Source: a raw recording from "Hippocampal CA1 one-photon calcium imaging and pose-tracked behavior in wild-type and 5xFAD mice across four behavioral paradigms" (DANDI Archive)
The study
A collection of 201 sessions from 47 mice, made for asking how CA1 cells represent place, movement, objects and context across days, genotypes and treatments (saline or the NMDA-receptor blocker MK-801).

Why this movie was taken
One recording of many, not chosen for its content. Wild-type female F41, 12 months, freely moving in a round 98 cm open field, day 2 of 3, after MK-801 (0.3 mg/kg i.p.). Head-mounted miniscope through a GRIN lens over dorsal CA1; GCaMP6s brightens as calcium rises in active neurons. Left: fluorescence, fixed contrast. Right: local dF/F above each pixel's 30th percentile, diffuse background removed, black 0 to white +42%; field-wide changes show only on the left. The clip lasts 59.43 s (178 frames, about 0.34 s apart, each averaging 10 raw frames), starting 333 s into the session, about 10 min after injection. Pixels 2.53 µm. Authors' motion-corrected, lossy video; no bleaching correction. Scored behaviour: mostly slow (1-9 cm/s) until about 34 s, then often faster (up to 17); rearing 12.1-12.6, 18.1-18.8, 23.5-24.1, 25.8-26.5, 29.4-30.6, 31.4-33.7, 42.6-43.9 s; by the wall until 49.5 s, centre 52.3-53.7 s.

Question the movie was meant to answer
Which parts of the field change in calcium signal, when, and does this vary with movement, rearing or position?

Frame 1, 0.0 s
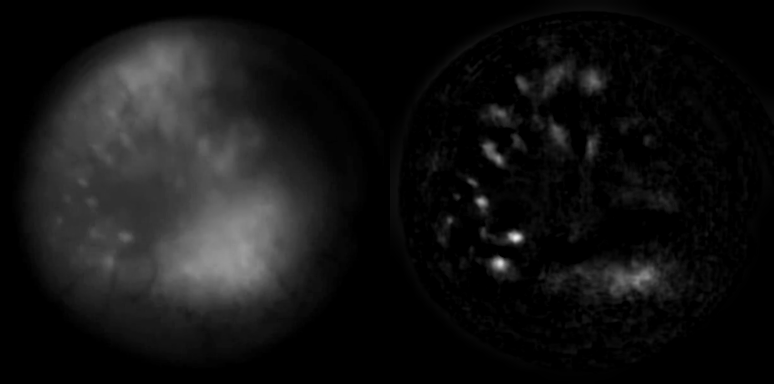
Through the lens we look down on dorsal CA1, where pyramidal neurons fire in calcium-admitting bursts, often when the mouse occupies a particular place. Each burst opens voltage-gated calcium channels, and GCaMP6s brightens within a fraction of a second, then fades over a second or more as calcium is pumped out, so the signal of a single cell is a smoothed record of spiking. CA3 and entorhinal inputs drive these cells, interneurons restrain them, and NMDA receptors help convert coincident input into bursts and plasticity. MK-801 blocks those receptors while they are open; in other work it makes rodents hyperactive (PMC10640442) and impairs CA1 place maps (PMC11592077). The recording asks whether CA1 activity still follows movement, rearing and position.

At this moment, with the mouse by the wall, a sparse set of cells is active. Two compact, soma-sized spots are well above their own baselines, with a weaker one nearby, and these are probably single neurons. The broader, softer patches elsewhere are more likely out-of-focus cells or pooled neuropil. Glia could also contribute, since the CAG promoter used here has labelled presumptive astrocytes elsewhere (PMC8426581). The large bright region in raw fluorescence is mostly standing signal, perhaps dense expression or out-of-focus tissue, because only its edge rises in dF/F. Dark branching lines are probably vessels absorbing light. One frame cannot tell rising from decaying transients.

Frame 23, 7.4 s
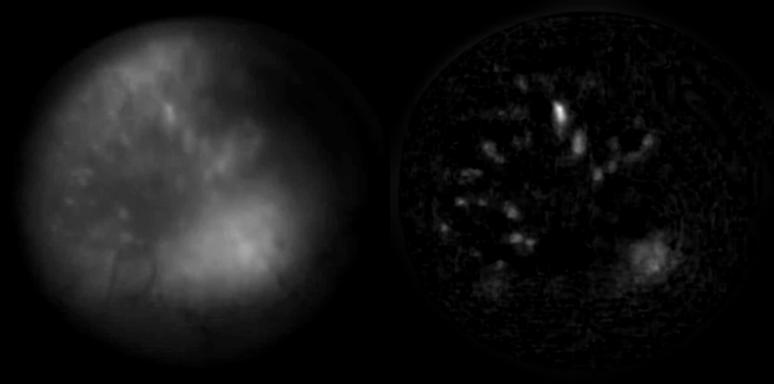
CA1 activity passes from one small set of neurons to another while the mouse stays by the wall without rearing. The two bright cells at the start were in the falling phase of their transients: they dim over about 4-5 s, slow enough to suggest GCaMP6s decay after strong bursts, perhaps with some continued firing. Meanwhile an elongated source near the top of the field peaks early and fades, then a source just beyond it rises from about 6 s to become the brightest, joined by a neighbour. These are probably separate cells that overlap in the one-photon image. Weaker cells to their right switch on from about 2-4 s.

The broad patch at the edge of the large bright region fades, and a rounder one rises about 75 µm away inside that region, so its interior is not purely standing signal; probably defocused cells there fire too.

No rear is needed for this turnover, but the mouse does speed up to about 9 cm/s at 2-4 s and slow again to 3, so movement, changing position along the wall or internally driven firing could each contribute. It shows MK-801 has not silenced CA1.

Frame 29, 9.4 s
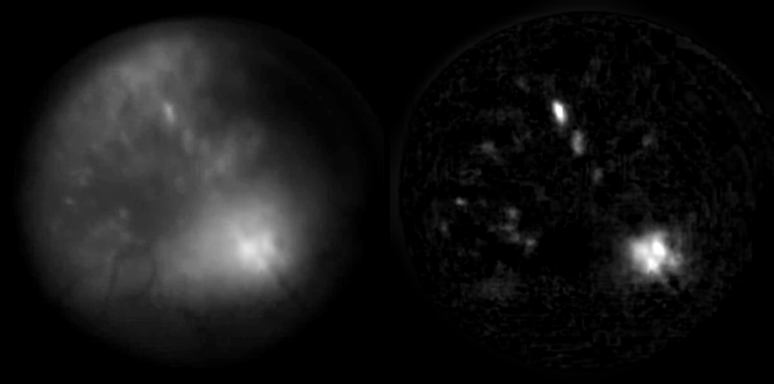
A local patch of CA1 inside the bright region is building up calcium while most of the scattered cells wind down. The patch brightens steadily for about 2 s, in raw fluorescence too, and resolves into several lobes, so the rise noted earlier was the start of a large event. One burst would normally lift GCaMP6s faster, so this ramp suggests sustained firing or cells joining one after another. The patch is roughly 100 µm across, several times wider than the bright cell near the top of the field, favouring a cluster with its neuropil, or scattered light from deeper cells. Dark vessels crossing it may help carve the lobes. Slow local calcium waves, described in other hippocampi expressing viral GCaMP (PMC11265795), are an alternative, though no travelling front is visible yet; slow glial calcium is another.

That bright cell stays high, which implies repeated firing, while its neighbour and the weaker cells on both sides fade. The mouse has slowed from as much as 9 cm/s to 1-3 cm/s and is barely moving, with no rear before 12.1 s, so neither running nor rearing explains the rise.

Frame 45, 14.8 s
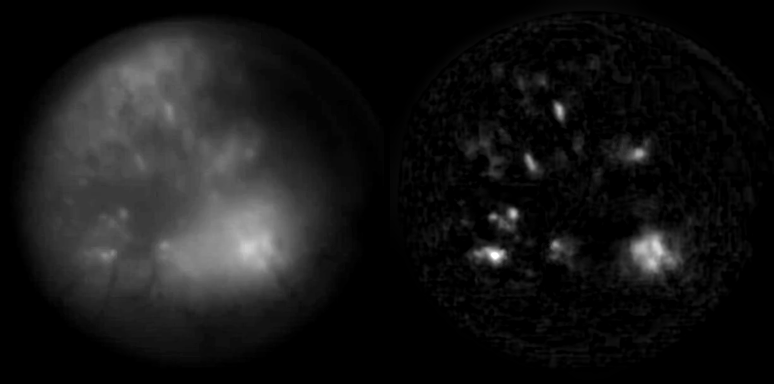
CA1's large local event peaks and begins to decay while separate neurons elsewhere become active. The patch is strongest at about 11-12 s, then dims over the next 3 s without moving or spreading. This weakens the travelling calcium-wave idea and fits a fixed cluster, with its neuropil, whose firing has eased while calcium is cleared. Its lobes reappear as it falls from the display ceiling. The bright cell near the top of the field also declines gradually, perhaps because residual firing slows its decay.

Across the field from the patch, compact cells appear by 12.1 s, and one group keeps brightening to 14.8 s. In the neighbouring group the brightest member changes, favouring separate neurons firing in turn. An elongated cell and one farther right join from about 13-14 s.

The mouse reared at 12.1-12.6 s, but the patch was already near its peak and the first new cells were already visible as the rear began. Preparation for rearing, location or internal drive remain possible; one rear cannot separate them.

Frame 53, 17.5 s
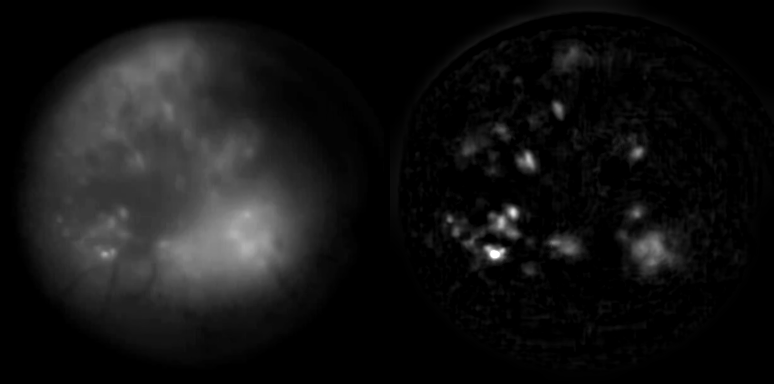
CA1 activity keeps building in the groups of cells across from the patch, as further neurons join those already active. The brightest cell there stays at the display ceiling throughout, so it probably keeps firing rather than decaying from one burst. Around it, small neighbours appear from about 16 s, and by 17.5 s the next group has gained a bright member beside its steady one.

The elongated cell dims until about 15.5 s, then becomes a two-lobed source at 16.1 s. A soma cannot widen like this, so a second neuron pressed against the first has probably fired. Another spot switches on beside the large patch from about 15 s and then holds.

The patch and the cell near the top continue their slow decline. More than 5 s after its peak, the patch is still elevated, suggesting some residual firing as well as calcium clearance.

The mouse remains slow at the wall without rearing, so this recruitment does not require a rear; the latest additions, however, come just before the 18.1 s rear.

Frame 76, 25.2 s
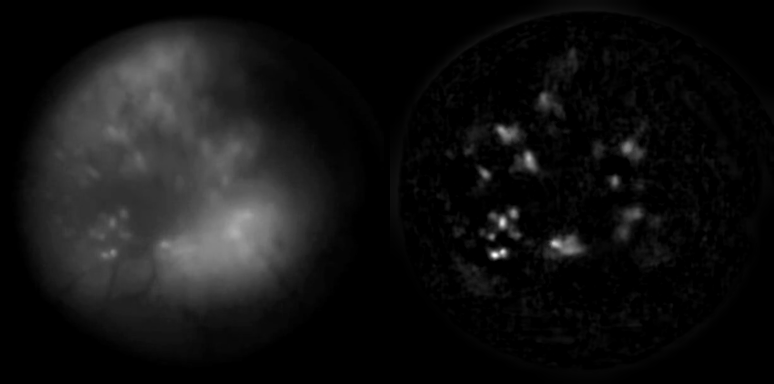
CA1 shifts from one dominant local event to a more distributed set of active neurons. The large patch drains almost to baseline by about 24 s without spreading, so its firing has probably stopped, while the spot beside it grows into a two-part source by 20-21.5 s.

In the groups across from it, activity peaks around 18.8 s, when a central neuron reaches the display ceiling, then eases slowly. The brightest "cell" is really two: a partner stands out beside it by 20.1 s, and both remain high, suggesting repeated firing. The elongated source narrows, widens again at 22.5 s, then narrows, supporting two overlapping neurons with separate firing.

Between these regions, a compact soma brightens from 20.1 s, followed by the softer signal around it, probably defocused neighbours or neuropil. Other cells join farther up the field by 21.5 s.

The central neuron's peak coincides with the 18.1-18.8 s rear, but it was already active beforehand. Most new recruitment falls between rears, and little changes across the 23.5 s rear beyond one small cell, so rearing is not a general trigger here.

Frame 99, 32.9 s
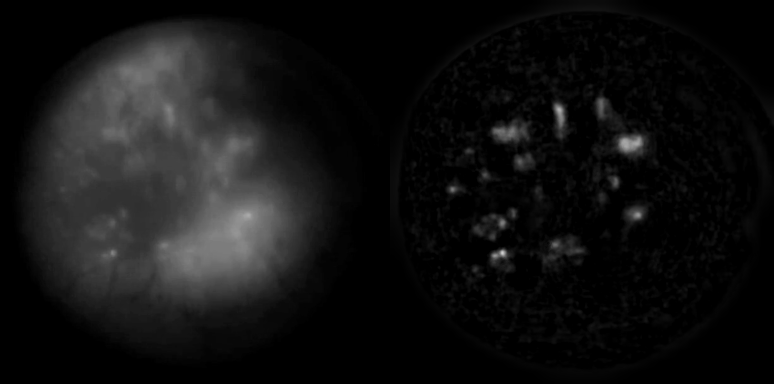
CA1 activity moves again, from the long-active groups to neurons farther up and across the field. The lower groups decline slowly. Their bright pair outlasts its neighbours but has dimmed by 32.9 s, so its prolonged firing is probably easing. The two-part source beside the old patch instead brightens again from about 27.5 s, mainly in its upper part.

Near the top, the bright cell of 7-15 s fires a second time: a source with the same position and elongated outline climbs from about 27 s, peaks around 28.9 s and fades gradually. This fits a fresh burst followed by calcium clearance, and it starts between rears. Its length could reflect two overlapping somata, or a soma with its dendrite.

Rearing has candidates but no common response. Around the 25.8 s rear, a small outlying cell and a partner to the first upper group switch on, the partner beginning about 0.3 s beforehand; that group later merges into a broad source. A midfield source appears at 29.6 s, just into the 29.4 s rear. A cluster on the opposite side had risen at 20-24 s and waned; it climbs again from 28.9 s and keeps building into the 31.4 s rear. It is a candidate for rear-linked firing, but its first rise began well before a rear.

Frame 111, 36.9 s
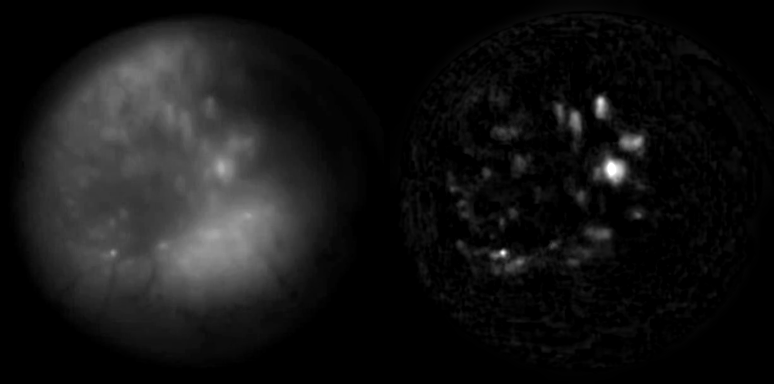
CA1 recruits a new set of neurons as the mouse leaves its rear at 33.7 s and accelerates to about 14 cm/s. An elongated cell near the top, faintly active during the rear, brightens from 34.2 s and stays high to 36.3 s, suggesting repeated firing. Below it, a source emerges at 35.6 s and reaches the display ceiling by 36.9 s, clearly in raw fluorescence too. Its broad halo could be light scattered from one strongly bursting cell, or close neighbours firing together. A midfield cell brightens and fades in the meantime, and by 36.9 s a second elongated source stands beside the older one.

This staggered order argues against one shared speed trigger for the single cells; changing position along the wall could equally recruit them in turn. The diffuse raw signal far from these cells also starts to climb, by about 5%, soon after running begins. One half of the candidate rear-linked cluster fades from 32.2 s while the other peaks at 34.3 s, after the rear ended, which makes rearing alone a poorer explanation.

Faint streaks appear along the lower vessels from about 34.6 s, in raw fluorescence as well. The vessels themselves stay within about half a micrometre, so weak out-of-focus cells or processes beside them are more likely than tissue shift.

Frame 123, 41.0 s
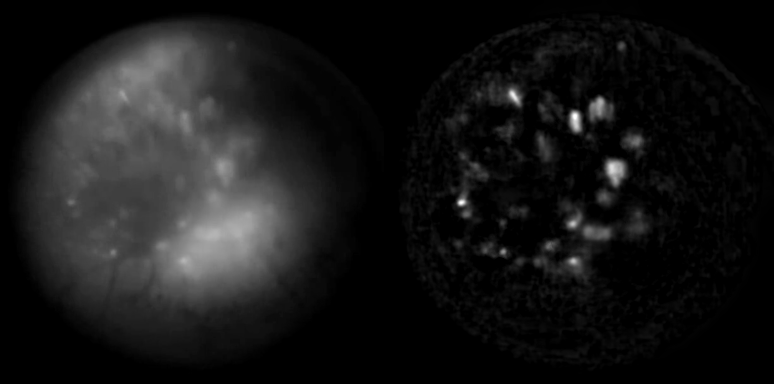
CA1 brightens as a whole during running, and then many neurons join almost together as the mouse slows. Raw fluorescence far from any bright cell climbs by about 20-25% between the start of running and 41 s. It is diffuse, so it could be pooled neuropil activity, delayed glial calcium, blood-volume change or a small change of focus.

The mouse stays by the wall at 14-17 cm/s until about 40 s, then about 5, with no rear. The strong source below the upper cells stays near the display ceiling until about 39.6 s, then dims, so its firing is probably easing. The second elongated cell wanes until 38.3 s, then reaches the ceiling within about 1.5 s, as expected from a fresh burst. A thin oblique source appears by 38.3 s and strengthens; it may be a dendrite or a narrow soma. Small cells at the opposite edge build from 38.9 s.

At 40.3-41.0 s comes the densest recruitment so far: a neighbour widens the first elongated source, and compact cells light up at the bright region's edge, two of them also in raw fluorescence. Shared drive could explain it, but it coincides with slowing rather than acceleration, and location also changes. The tissue shifts by about 1 µm near 40 s, so the softer new patches are less certain.

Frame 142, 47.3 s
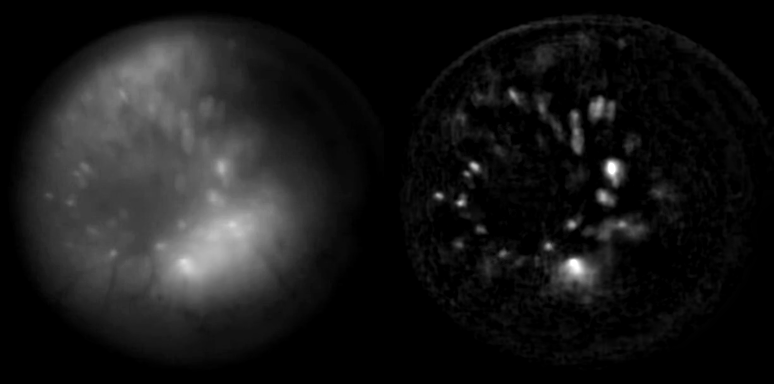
CA1 recruits cells around the 42.6-43.9 s rear, then two strong bursts follow after it. Small cells at the edge opposite the bright region switch on by 42.0 s, before the rear, and stay raised. The cell just below the strong upper source brightens from the rear's start and peaks around 44.3-45.3 s. A weaker source at the same site rose within the 29.4 s rear, but not at the other five, so any link to rearing is inconsistent. By 44.3 s a lower partner extends the second elongated source. It is the neuron that fired beside the brightest cell at about 8 s, now active again without needing a rear the first time. Its neighbouring group also peaks. The mouse is slower here, about 5 cm/s, than during the run before, so faster movement does not explain these additions, though location may.

The strong source fades until 45.3 s, then its upper core reaches the ceiling by 47.3 s. Earlier, its lower tip was brighter, so it probably contains at least two neurons, favouring the neighbour explanation for its halo.

Within the bright region, a long-active compact cell surges between 46.3 and 47.3 s, also in raw fluorescence. Its soft halo rises with it, suggesting scattered light or co-active neuropil. This abrupt rise contrasts with the earlier patch's slow ramp and fits a strong burst. It comes more than 2 s after the rear, as the mouse speeds up again to about 17 cm/s.

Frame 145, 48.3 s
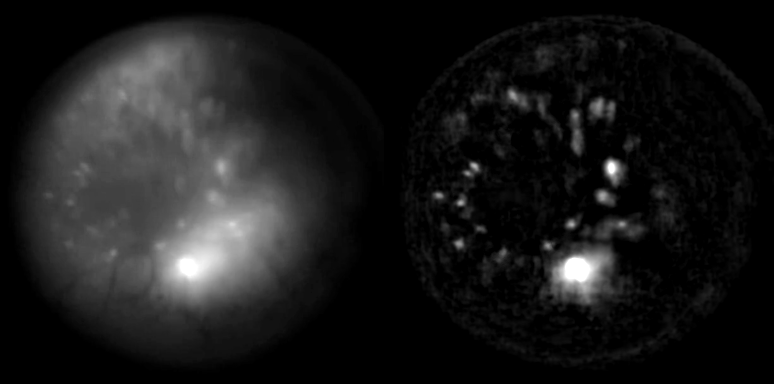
One neuron or tight cluster inside CA1's bright region keeps loading calcium while most other active cells hold or decline. It passes the dF/F display ceiling and then reaches saturation in raw fluorescence too. A single brief burst should bring GCaMP6s to its peak sooner, so this climb, now about 2 s long, revises my reading of one abrupt burst: sustained or repeated firing is more likely, perhaps with neighbours joining.

The saturated core becomes wider and less regular by 48.3 s, at least twice as wide as nearby cells. Co-active neighbours would do this, but so would scattered light from one very bright cell pushed past the ceiling. The halo grows on both sides while its centre drifts by about 30 µm from the original compact cell. That favours neighbours joining, but is too little to tell this from the start of a travelling calcium wave.

The strong upper source and its lower neighbour dim slightly, while one small cell on the opposite side brightens. The drive is therefore local rather than field-wide. The mouse is running by the wall and not rearing, so rearing is not needed to sustain this event; running accompanies it, though the earlier patch built up with the mouse nearly still.

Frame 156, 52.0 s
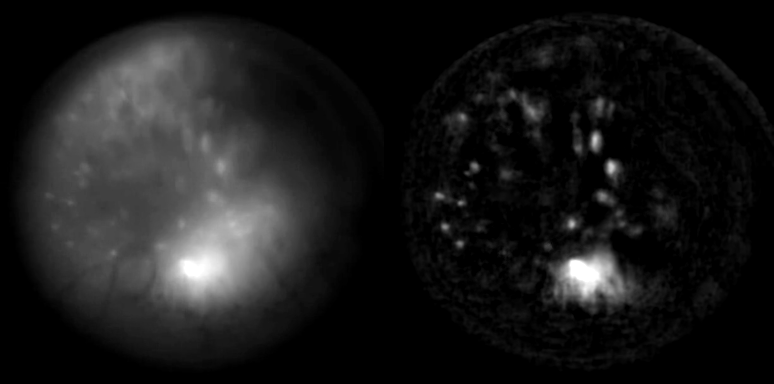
CA1's large event in the bright region first recruits tissue to one side of its original core, then starts to subside. From 48.3 to 49.7 s the saturated area widens asymmetrically, and by 52.0 s it has shrunk to an irregular core with a lobe beside it, while the halo stays extended on that side. Scattered light from one fixed cell should widen more evenly, so I now favour several neighbours, with their neuropil, joining the first cell. The signal's edge on that flank creeps outward at roughly 10 µm/s while the opposite edge retreats only slightly, so a slow local calcium spread is also possible. It stays within the bright region.

Near the top, the lower end of the elongated source brightens around 50.4-50.7 s, then dims. A compact neuron beside it switches on between 51.4 and 52.0 s, also in raw fluorescence, as a fresh burst would. The mouse left the wall at 49.5 s and nears the centre, so this cell is a candidate for position-linked firing, from a single pass. The large event began at the wall, so leaving it was not the trigger.

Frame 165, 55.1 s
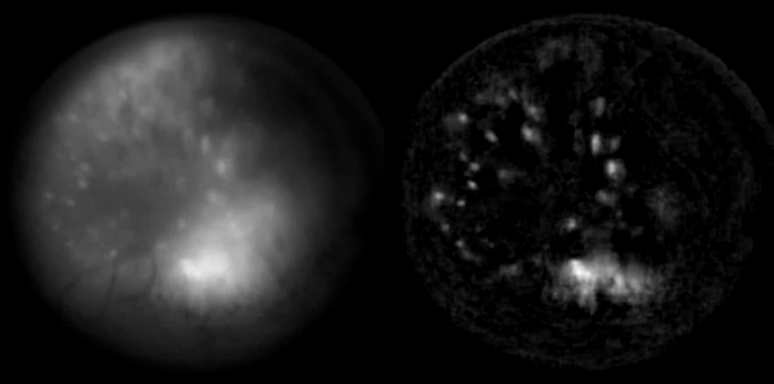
CA1's large event is moving sideways: its original core empties while tissue on one flank fills. The core shrinks after 52.4 s and has mostly left the display ceiling by 55.1 s, whereas the flank signal extends farther along the bright region, in raw fluorescence too. The leading edge advances at about 12 µm/s and the trailing edge now follows it. Light scattered from the core should fade with it, so this needs separate calcium rises in the flank. A slow local calcium wave is therefore a serious alternative to neighbours firing in sequence; waves in CA1 with viral GCaMP, there under the synapsin promoter, moved at 5-25 µm/s (PMC11265795). The flank's uneven texture probably combines several cells, neuropil and vessel shadows.

Elsewhere, the neuron that had just switched on near the top peaks around 52.4 s and decays, while a neighbour appears beside it by 53.7 s. Across the field, compact cells switch on by 53.1 s and another brightens from 53.7 s. These additions begin around the centre visit (52.3-53.7 s), which was also a fast run, and several remain active afterwards. Slow GCaMP6s decay or continued firing could explain that, and one visit cannot establish place coding.

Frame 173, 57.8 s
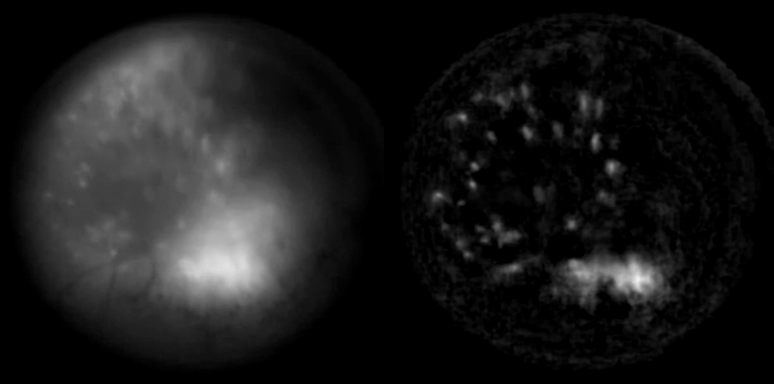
CA1's large event passes from its original core to the flank: the two are about equally bright at 56.1 s, then the flank climbs while the core keeps fading, and by 57.8 s the flank reaches the ceiling. The brightest point jumps by roughly 140 µm because the second lobe overtakes the first, but the outer edge has advanced continuously, now at about 20 µm/s. Ordered, slow recruitment of adjoining tissue at this pace strengthens the local calcium-wave reading. Neighbouring cells firing in sequence remain possible, since vessel shadows and scatter blur the space between.

Separately, a cluster of small neurons above the lower vessels builds from 56.1 s, also in raw fluorescence, while cells near the top and in midfield join at 56.7-57.8 s. The long-active upper cells slowly dim. A thin streak along the vessels begins to brighten in raw fluorescence at 57.8 s, probably a cell or process there. No rear is scored, and the mouse has left the centre, so neither is needed for this recruitment; movement or location may still contribute.

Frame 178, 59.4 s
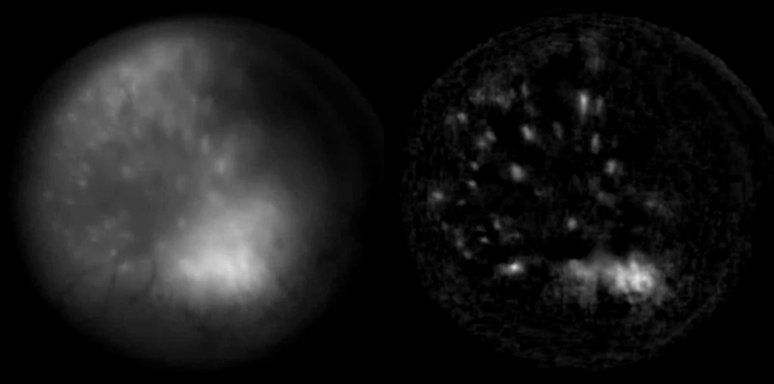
CA1's large event stalls on the flank, while single neurons keep switching on elsewhere. The flank lobe stops advancing and eases slightly from its peak, and the original core stays dimmer but elevated. Over these 1.6 s the event neither crosses the field nor collapses, so a slow local wave and sequential firing of neighbours both remain possible.

Near the top, one of two side-by-side elongated sources becomes clearly the brighter by about 58.8 s. A midfield soma rises from barely visible at 59.1 s to bright at 59.4 s, also in raw fluorescence, as expected from a fresh burst. The streak by the lower vessels sharpens into a compact source from 58.1 s and persists, doubling its local raw contrast, so it probably includes an active neuron. The small cluster above it fades, so its firing has probably eased.

No rear is scored here. Across the clip, cells turned over at the wall, in the centre and between rears, so no single scored behaviour accounts for them, whereas the diffuse whole-field signal rose after running began and stayed raised; testing place coding needs repeated visits.

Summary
CA1 neurons fire bursts that admit calcium. GCaMP6s reports these as rises followed by slower decays while calcium is cleared. Under MK-801, activity continued and passed between small sets of neurons. From 0 to 7 s the first bright cells decayed while others rose near the top of the field. At 7-12 s a broad patch in the bright region ramped up with the mouse nearly still, then drained by about 24 s without spreading. Groups across from it built from 12 s, peaked near 19 s and declined slowly. From 27 s recruitment moved to upper and opposite cells, including a second firing of the bright cell from 7-15 s. Once the mouse ran, from 34 s, diffuse fluorescence across the field rose by 20-25%, and the densest recruitment came at 40-41 s as it slowed. At 46-48 s a second large event saturated in the bright region. Its core faded after 52 s, its edge crept along the flank, and a flank lobe peaked near 58 s.

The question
Partly. The movie shows clearly where and when calcium changes: compact cells across the upper and opposite fields (17.5, 36.9, 52.0 s), and broad events within the bright region (17.5, 52.0, 59.4 s). Movement has the clearest relation: raw fluorescence across the field rose after running began (41.0 s) and stayed raised. The same link appears in the drug-free session of this mouse and in another MK-801 mouse, but its source (neuropil, glia, blood or focus) is unknown. Rearing has no general effect: about as many sources rose at rear onsets as at other times, and one rose in only two of seven rears (47.3 s). Cells switching on near the only centre visit (52.0 s) are candidates from a single pass. Without a matched saline recording, no MK-801 effect can be inferred.

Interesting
1. The bright region produces broad, slow events that can move. From 49 to 58 s the edge advanced about 120 µm, at roughly 14 µm/s, within the 5-25 µm/s of CA1 calcium microwaves seen with viral GCaMP (PMC11265795). A local wave, neighbours firing in sequence, or glia (the CAG promoter is not neuron-specific) could explain it. A similar broad event occurs there in this mouse's drug-free session a day later, so MK-801 is not required. Two-photon imaging with neuron-restricted, lower expression would separate these.

2. The flank lobe at 59.4 s lies within about 25 µm of the patch fading at 0.0 s. This suggests a site prone to repeated activation, or a location-linked group. The overlap is fairly sure, but rests on two events. Event maps across the full session, aligned to position, would test it.

3. Some single cells repeat: the bright upper cell fired at 7-15 and again at 27-29 s, and its neighbour at 8 and 44 s. Each matches its earlier outline closely, yet the behaviour differed. Internal drive or revisited places could cause this; position tracking across the session, with matched saline recordings, would tell.

